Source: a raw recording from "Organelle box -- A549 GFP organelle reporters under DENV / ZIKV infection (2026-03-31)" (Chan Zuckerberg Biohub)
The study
Live A549 human lung adenocarcinoma cells, each well carrying one GFP-tagged organelle marker, were imaged in 3D every 6 h on a spinning-disk confocal, in two uninfected wells, one dengue-infected and one Zika-infected. With this marker there are 9 dengue fields (well C3), 9 Zika (D3) and 17 uninfected (A3, B3).

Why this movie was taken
It is one field of the dengue well in a systematic collection, not chosen for what it shows; it may be uneventful. Left: GFP-EEA1, a marker for early endosomes, as a maximum projection that may not span the cells' whole depth. Right: label-free phase of the same field, one plane. No channel reports which cells are infected. Four frames, at 0, 6, 12 and 18 h after the first; filming began a few hours after virus was added, exact delay and dose not given. 0.352 µm per pixel, each panel about 210 µm wide. Fluorescence is reduced in size, with fixed contrast and gamma 0.7; the brightest parts can saturate. No correction for bleaching, drift or focus. Cells can move, divide or detach unseen between frames. Fields of one well may overlap and are not independent replicates.

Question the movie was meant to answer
Do the distribution, number or brightness of EEA1-marked structures, or the cells' shape and number, change over 18 h in the dengue-infected well, and does any change differ from uninfected or Zika fields?

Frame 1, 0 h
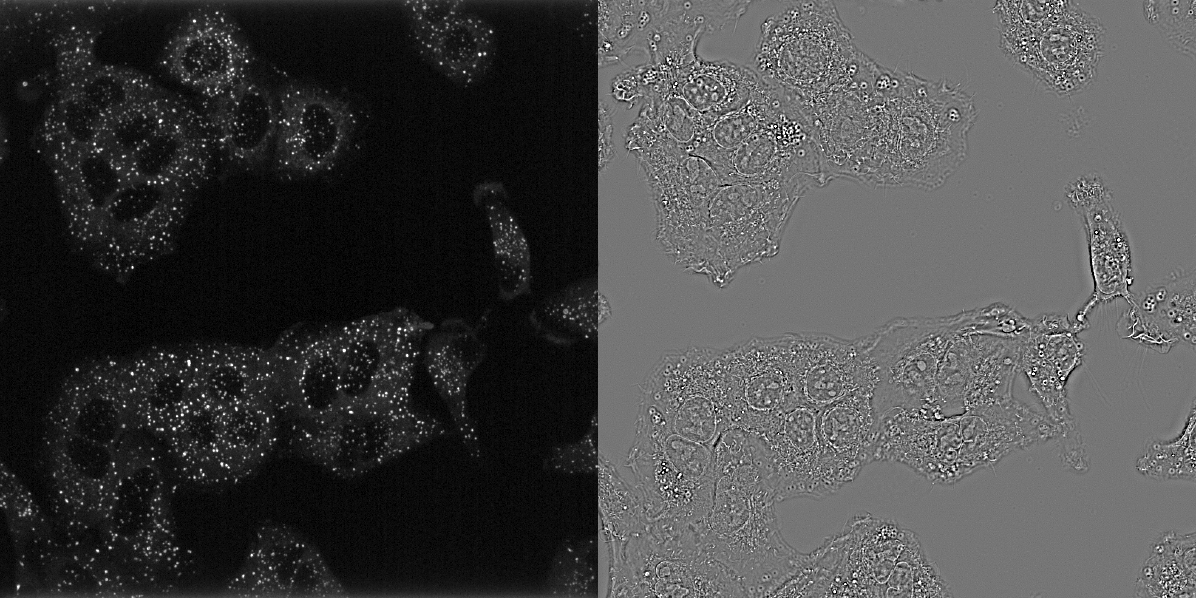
These A549 lung epithelial cells are sorting incoming cargo through a well-populated early endosome system. EEA1 is a cytosolic protein that docks onto early endosomes by binding Rab5 and the lipid PI3P, then tethers vesicles so they can fuse. GFP-EEA1 therefore appears both as puncta, which are endosomes or clusters too small to resolve, and as a faint cytosolic pool that leaves the nuclei dark. In other work, dengue enters mainly by clathrin-mediated endocytosis, passes through early endosomes, fuses from acidified endosomes and then replicates on ER-derived membranes. Filming began hours after virus was added, so the series mostly probes whether later infection disturbs this compartment, rather than the first entry.

At this point the cells look healthy: they lie flat in cohesive islands with intact nuclei and nucleoli, alongside a few narrow, elongated cells at or beyond the island edges. Puncta are scattered from around the nucleus to the periphery, without one dominant cluster; those overlying nuclei probably sit above or below them in the projection. Cells differ in punctum density and cytosolic haze, perhaps through reporter expression or cell thickness. Some contain phase-visible vesicles or vacuoles, which cannot be attributed to dengue. Nothing here identifies an infected cell, so this is a starting point, not an uninfected baseline.

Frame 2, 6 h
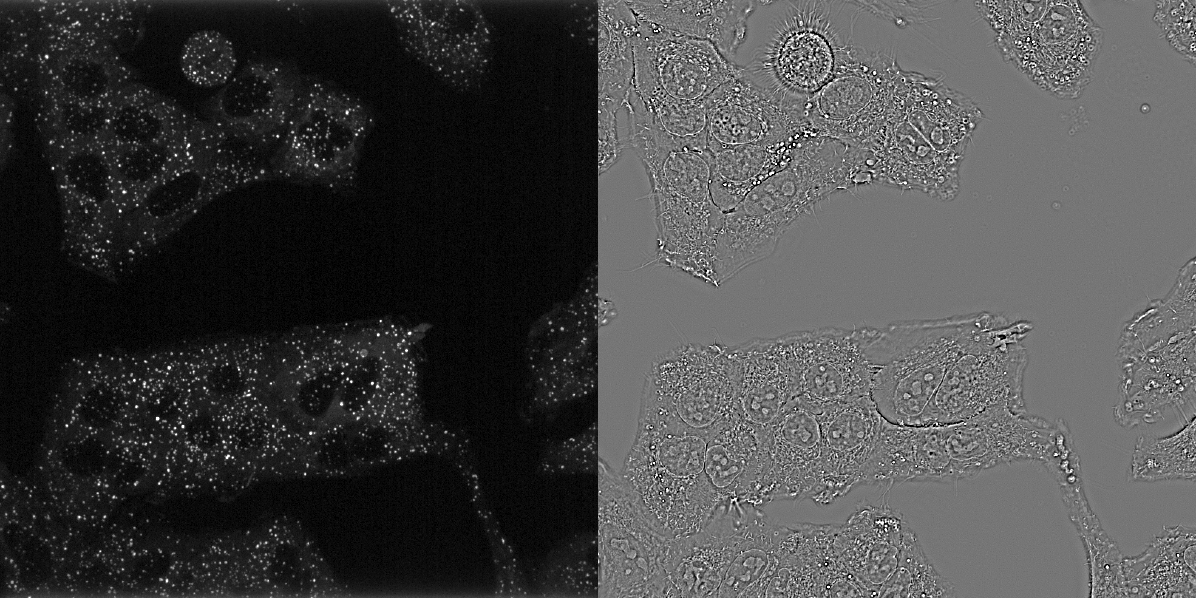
The cells keep remodelling their islands while the early endosome system stays much the same. In the upper island, one cell has rounded into a ball that remains anchored by radiating retraction fibres, where a flat cell with dense puncta around its nucleus lay at 0 h. EEA1 puncta fill its outline with no dark nucleus, which fits mitotic rounding after nuclear envelope breakdown. Chromosomes are not labelled, so early detachment or death remains possible, although there is no obvious blebbing or fragmentation.

Neighbouring cells have spread along the island's lower margin, probably by lamellipodial crawling. The two narrow cells have left their earlier positions, and a long, punctate process now bridges the lower island's tip and the cells below it. It widens away from the island, so it probably belongs to a cell outside it, perhaps one of the narrow cells, rather than trailing from the island. Six-hour gaps prevent tracing whether they migrated, spread or detached.

EEA1 still marks dispersed puncta at nearly the same density, so its membrane recruitment persists without wholesale collapse around nuclei. One rimmed disc about 3 µm across in the lower island suggests an enlarged endosome; a smaller one, about 2 µm, lay in a different cell at 0 h. None of this is specific to dengue.

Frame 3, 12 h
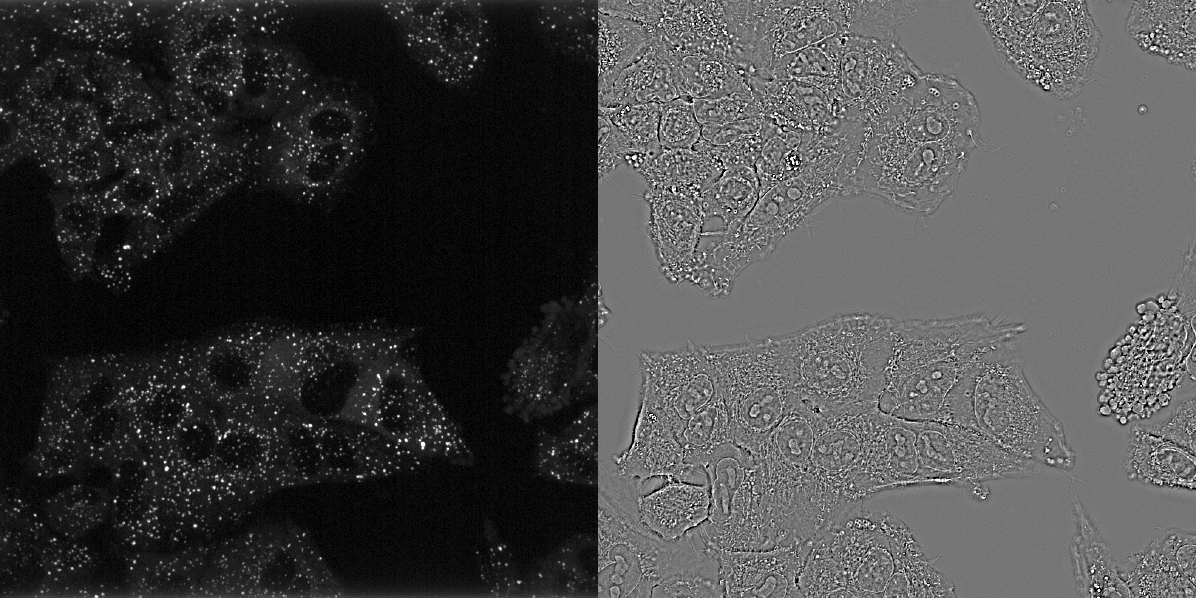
One cell at the right margin is now blebbing over most of its surface, a sign that its actomyosin cortex is contracting and detaching from the membrane. Diffuse GFP-EEA1 fills the blebs, which are a few micrometres wide, while puncta stay in the cell body, so cytosol is pushed out but not lost wholesale. Its puncta are dimmer than those of the flat cells there at 6 h. Apoptosis is possible, but the cell is still attached and unfragmented. Cells also bleb without dying, in migration, mitotic rounding and cytokinesis (PMC5425256), and one cell cannot be blamed on dengue.

A second cell, below the lower island, has contracted into a thick-edged polygon on retraction fibres. It has no distinct nucleus or nucleoli and only small, dim puncta, so it may be entering mitosis or simply retracting.

The ball-shaped cell is gone and the upper island is more crowded, from about ten nuclei to at least fifteen. One division adds only one nucleus, so several divisions, or cells moving in, are needed. Near its lower corner, neighbours have parted around a small gap crossed by a strand. The lower island is now separated from the long process and ends in a blunt point, while its underside has spread to meet the cells below.

Elsewhere EEA1 still marks dispersed puncta, somewhat denser at the island's tip, and the enlarged disc is no longer evident. Cells keep recruiting EEA1, without a field-wide early endosome collapse.

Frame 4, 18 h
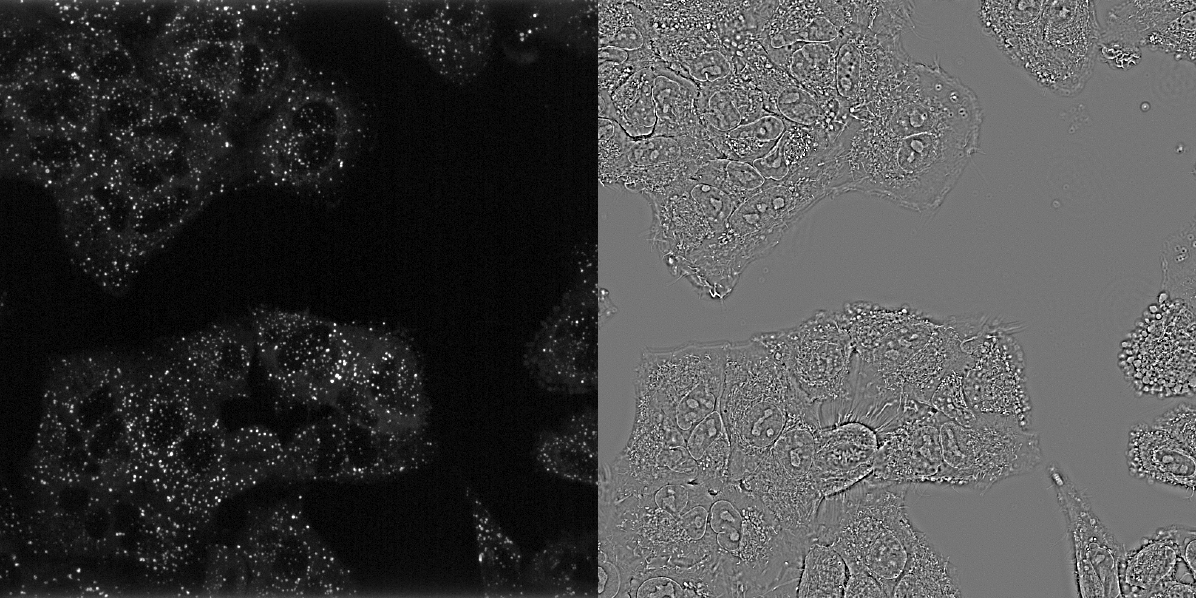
A cell in the lower island is probably entering mitosis, and its rounding helps open a gap of roughly 200 µm² between it and its neighbours. At 12 h a flat cell here had a clear nucleus with nucleoli. Now an oval, thick-edged cell holds a coarse, rod-like texture in place of a nucleus with nucleoli, matching a faint dark band in GFP-EEA1 flanked by puncta. That fits condensing chromosomes, though they are unlabelled. Retraction fibres, thin membrane strands still held at old adhesion sites, radiate from it across the gap.

Below the island, the polygonal cell has gone and two apposed nuclei lie in a flat area in its place. This fits division or simple respreading. The upper island's small gap has also closed, so contraction and parting are reversible here.

Fine blebs now line several cells: the island's withdrawn end cell, its top and lower edges, and cells at the right margin. A heavily blebbed cell remains there. If it is the same one, its persistence without fragmentation and its brighter puncta argue against rapid apoptosis. A small vesicular body near the upper cells is probably cell remains.

Larger, brighter EEA1 puncta gather beside nuclei near the gap, perhaps because endosomes are fusing or clustering, or because shrinking cells pack them more densely in projection. Most cells keep dispersed puncta, so the EEA1 change is local and cannot be assigned to dengue from this field.

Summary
Early endosomes receive cargo from the plasma membrane. EEA1 docks on them through Rab5 and PI3P and tethers vesicles for fusion, so bright GFP-EEA1 puncta report continuing recruitment. At 0 h, flat A549 cells in cohesive islands carried many dispersed puncta over a faint cytosolic pool. By 6 h the islands had remodelled and one cell had rounded on retraction fibres, probably for mitosis, with puncta throughout its outline. By 12 h the round cell was gone and the upper island held at least fifteen nuclei instead of about ten, more than one division can supply. A right-margin cell was blebbing heavily, and another cell had contracted below the lower island. By 18 h two apposed nuclei lay where that cell had been, a lower-island cell was probably entering mitosis beside a new gap, and fine blebs lined several cells. Larger, brighter puncta lay beside nuclei near the gap. Most other cells stayed flat, with dispersed puncta, so early endosomes persisted overall.

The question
The movie, with five comparison fields, answers the question partly. Field-wide, EEA1 did not change: automatic counts gave 58, 60, 58 and 56 puncta per 1000 µm² of cell area, with steady punctum brightness and cytosolic haze. Locally, brighter puncta gathered in the lower island at 18 h. The densest groups of bright puncta were no larger than in an uninfected field. Over 18 h, density went from 51 to 58 and 58 to 77 in two uninfected fields, 63 to 75 in one Zika field, and 62 to 69 and 76 to 71 in two other dengue fields. This field's flat count lies within that spread, but the rise in both uninfected fields leaves a small difference open. Cells covered more of the field (60 to 67%), as in both uninfected fields. Rounding and contraction on retraction fibres occurred in both uninfected fields, and extensive blebbing at the start of one, so none is specific to dengue. So few fields cannot exclude a difference in frequency, and no frame identifies an infected cell.

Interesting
1. Brighter EEA1 puncta gathered beside nuclei at 18 h in the part of the lower island that had contracted and blebbed. Puncta at its tip were denser, but not brighter, at 12 h. Endosome fusion or simple packing could explain this. Confidence is moderate for the change, low for a link to stress. Frequent 3D imaging with a membrane marker, then viral-antigen staining, would separate fusion from packing and test infection.

2. A heavily blebbed cell occupied the right margin at both 12 and 18 h, and by 18 h several other cells had fine blebs. If it is the same cell, blebbing was prolonged without fragmentation, perhaps through sustained contractility or slow death. Confidence in its identity is moderate, and low for mechanism. Imaging every few minutes with caspase and membrane-integrity dyes, with ROCK inhibition, and blebbing scored in all wells, would test this.

3. The rounded cell at 6 h and the probable mitotic cell at 18 h both kept discrete EEA1 puncta, so if mitotic, they retained EEA1-positive endosomes that daughters could inherit. Confidence is high for the puncta, moderate for mitosis. Labelled chromatin and minute-scale 3D tracking would test both retention and partitioning.

